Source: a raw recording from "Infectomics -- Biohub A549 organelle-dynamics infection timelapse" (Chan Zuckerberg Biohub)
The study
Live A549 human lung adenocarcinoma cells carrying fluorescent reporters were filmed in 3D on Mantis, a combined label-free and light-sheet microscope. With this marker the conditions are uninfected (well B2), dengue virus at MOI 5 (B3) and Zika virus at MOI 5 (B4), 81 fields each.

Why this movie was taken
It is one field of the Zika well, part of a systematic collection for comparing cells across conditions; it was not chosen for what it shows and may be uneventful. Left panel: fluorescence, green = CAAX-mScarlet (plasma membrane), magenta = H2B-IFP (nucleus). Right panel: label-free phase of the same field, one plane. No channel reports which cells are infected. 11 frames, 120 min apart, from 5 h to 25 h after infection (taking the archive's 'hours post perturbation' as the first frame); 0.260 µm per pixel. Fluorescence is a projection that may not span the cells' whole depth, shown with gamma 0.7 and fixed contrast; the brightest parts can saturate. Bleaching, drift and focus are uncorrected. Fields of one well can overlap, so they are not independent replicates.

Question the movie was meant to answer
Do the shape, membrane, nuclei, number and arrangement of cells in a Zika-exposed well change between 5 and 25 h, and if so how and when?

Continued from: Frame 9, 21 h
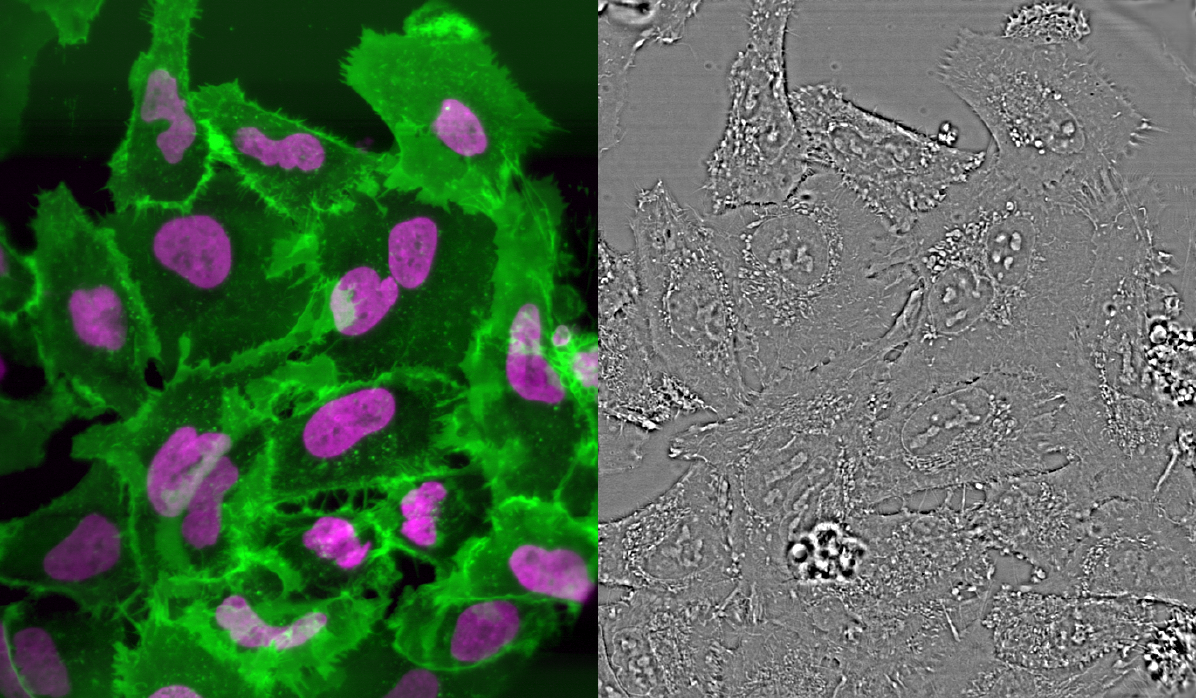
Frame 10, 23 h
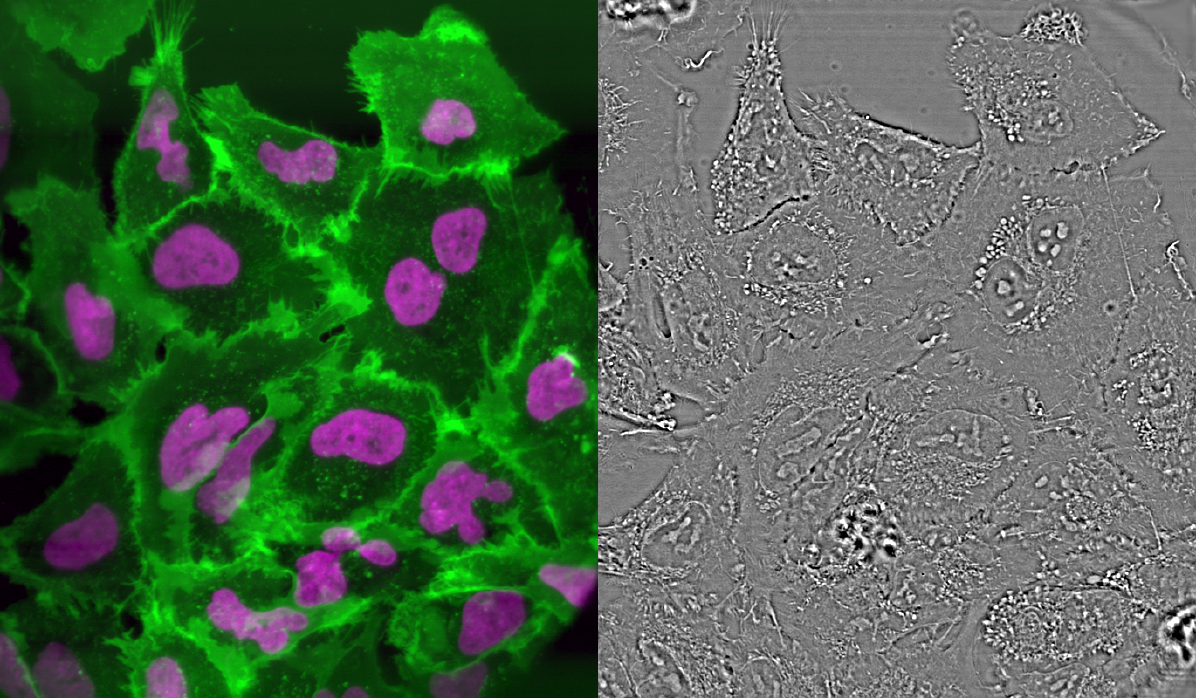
The new daughters in the lower centre are re-entering interphase with badly formed nuclei. Their chromatin has dimmed and spread, supporting the division inferred at 21 h, but one nucleus now carries lobes on narrow necks and the other has two smaller chromatin bodies beside it. Lagging or tangled chromosomes were probably enclosed separately as the envelopes reformed. The daughters have respread and sealed the strand-crossed gaps.

The likely binucleate cell has spread widely, and one continuous border now encloses both nuclei. This favours failed cytokinesis; a narrow gap separates the nuclei, so no persistent chromatin link is evident. Phase-dense and bright vesicles are conspicuous around them, but could be lipid droplets or endosomes as readily as virus-related vacuoles.

At the right edge, the apoptotic fragments have left view, probably by detachment or drift, although engulfment is possible. The neighbouring cell remains spread, its nucleus compact and lobed. Death has not visibly spread through the sheet.

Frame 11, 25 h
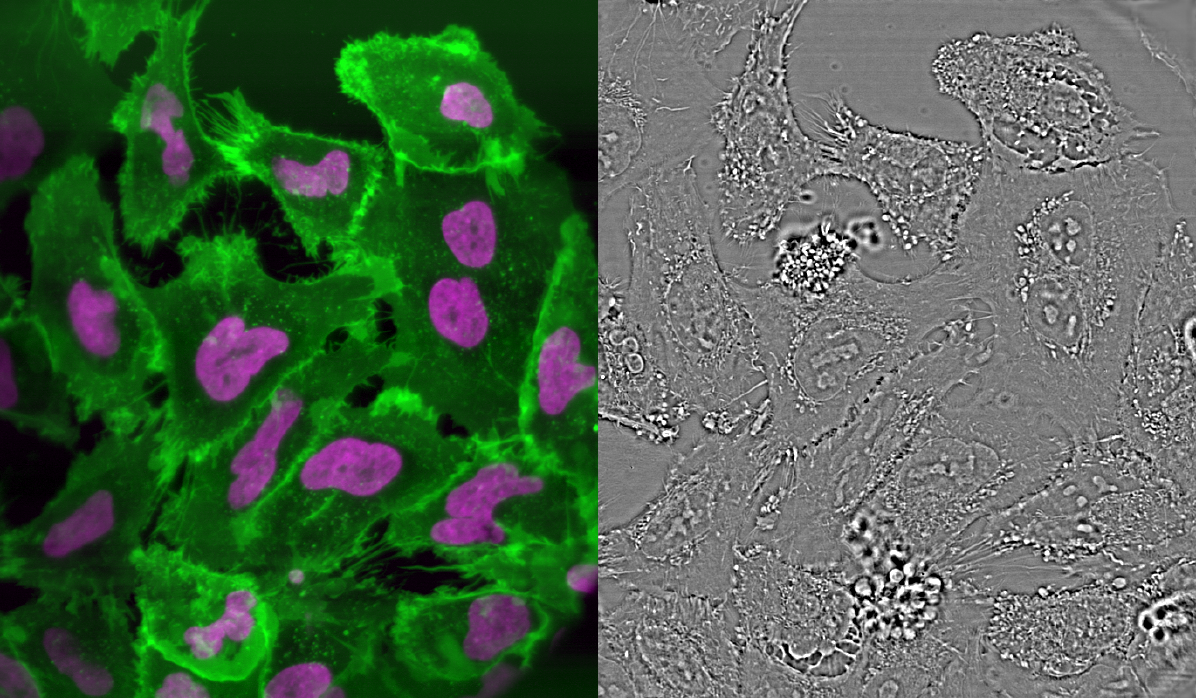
Cell loss is now opening the sheet, the clearest change so far. Two cells have probably died by apoptosis. The cell with the large oval nucleus below the upper pair is gone, leaving a rounded gap crossed by retraction fibres and a granular, blebbed cluster about 25 µm across in phase. Mitotic rounding would look different: earlier dividing cells here were smooth in phase and kept their chromatin in view. In the lower centre, the daughter with two satellite chromatin bodies has been replaced by a grape-like cluster of vesicles around one small H2B-IFP body holding only a few per cent of its former chromatin signal; the rest is degraded or raised above the projected depth. The cluster has grown and now covers the daughter's place, with part of the older one possibly still beside it, so it is not simply the earlier corpse drifting past.

Segregation errors could have doomed the daughter, yet its sister survives, flat and well spread with a nucleus still lobed on narrow necks. A neighbour with a dumbbell-shaped nucleus is the one that looks raised and ruffled. The first cell had no obvious nuclear defect. Zika-induced death fits the timing but is unproven here.

Meanwhile the cell with the cleft nucleus has moved up toward the gap, small openings have returned along seams, and the upper right cell has contracted. The likely binucleate cell remains spread.

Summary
CAAX-mScarlet and H2B-IFP show a motile A549 tumour sheet that kept dividing, spreading and rearranging after Zika exposure. A probable daughter pair present at 5 h had at least partly respread by 7 h, and further likely divisions followed around 7–9 h, 15–17 h and 19–21 h. Nuclei visible in the field rose from about 13 at 5 h to 19 at 15 h, then levelled near 20, though migration contributes to these counts. Lamellae closed most gaps by 15–17 h, but the seams reopened repeatedly as cells slid or retracted. Several probable divisions gave lobed nuclei or small chromatin bodies, three left H2B-IFP threads between or trailing from daughter nuclei (9, 11 and 19–23 h), and one cell probably became binucleate at 13 h.

Cell loss probably began by 19 h, when one nucleus vanished beneath a rounded body that was followed by a blebbed cluster at 21 h. Chromatin fragments and blebs marked apoptosis at the right edge at 21 h. By 25 h two more cells had probably died, one leaving a gap and one a vesicle cluster with a remnant of chromatin.

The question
The movie answers partly: it shows change, but not its cause. Cells became more numerous and formed a more continuous sheet between 5 and 15 h, the opposite of early cell loss. From about 19 h, about four probable deaths appear, at a time compatible with Zika. In the two other Zika fields examined, blebbed clusters also appeared by 21–25 h, whereas three uninfected fields had no large ones at those times and one small one. That contrast points toward infection, but each condition is one well and no marker shows which cells were infected. In other work, wild-type A549 cells given low doses of Zika showed little apoptosis over days (PMC7349056), so death here cannot be assumed to be viral. Membranes changed mainly with migration, division and later blebbing. Nuclei were often lobed or indented, but abnormal ones were present at 5 h, some indentations reversed, and uninfected fields show lobed and indented nuclei too. Most cells still looked spread and viable at 25 h.

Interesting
First, two likely sisters joined by an H2B-IFP bridge at 11 h came back together, and their nuclei shared one cell outline from 23 h. The bridge probably led to late cytokinesis failure, as known from other cells (PMC8699595), though fusion is possible. Binucleation is likely, its route uncertain. Imaging every 5–10 min with a midbody marker and full-depth membrane stacks would test this.

Second, poorly segregated daughters seen at 21–23 h were followed by the apparent loss of one by 25 h, while its equally misshapen sister survived. Segregation errors may predispose cells to death, with or without Zika, but a cell with a normal-looking nucleus died too. Lineage tracking with a caspase reporter across all three wells could test it.

Third, nuclei indented and straightened over hours, one beside a CAAX-poor zone at 15 h. Organelles, migration forces or viral compartments, which bend nuclei in other cells (PMC8699624), could press on them. The shape changes are clear, the cause is not. A live ER reporter, followed by staining the same cells for Zika NS3 or double-stranded RNA, would help.

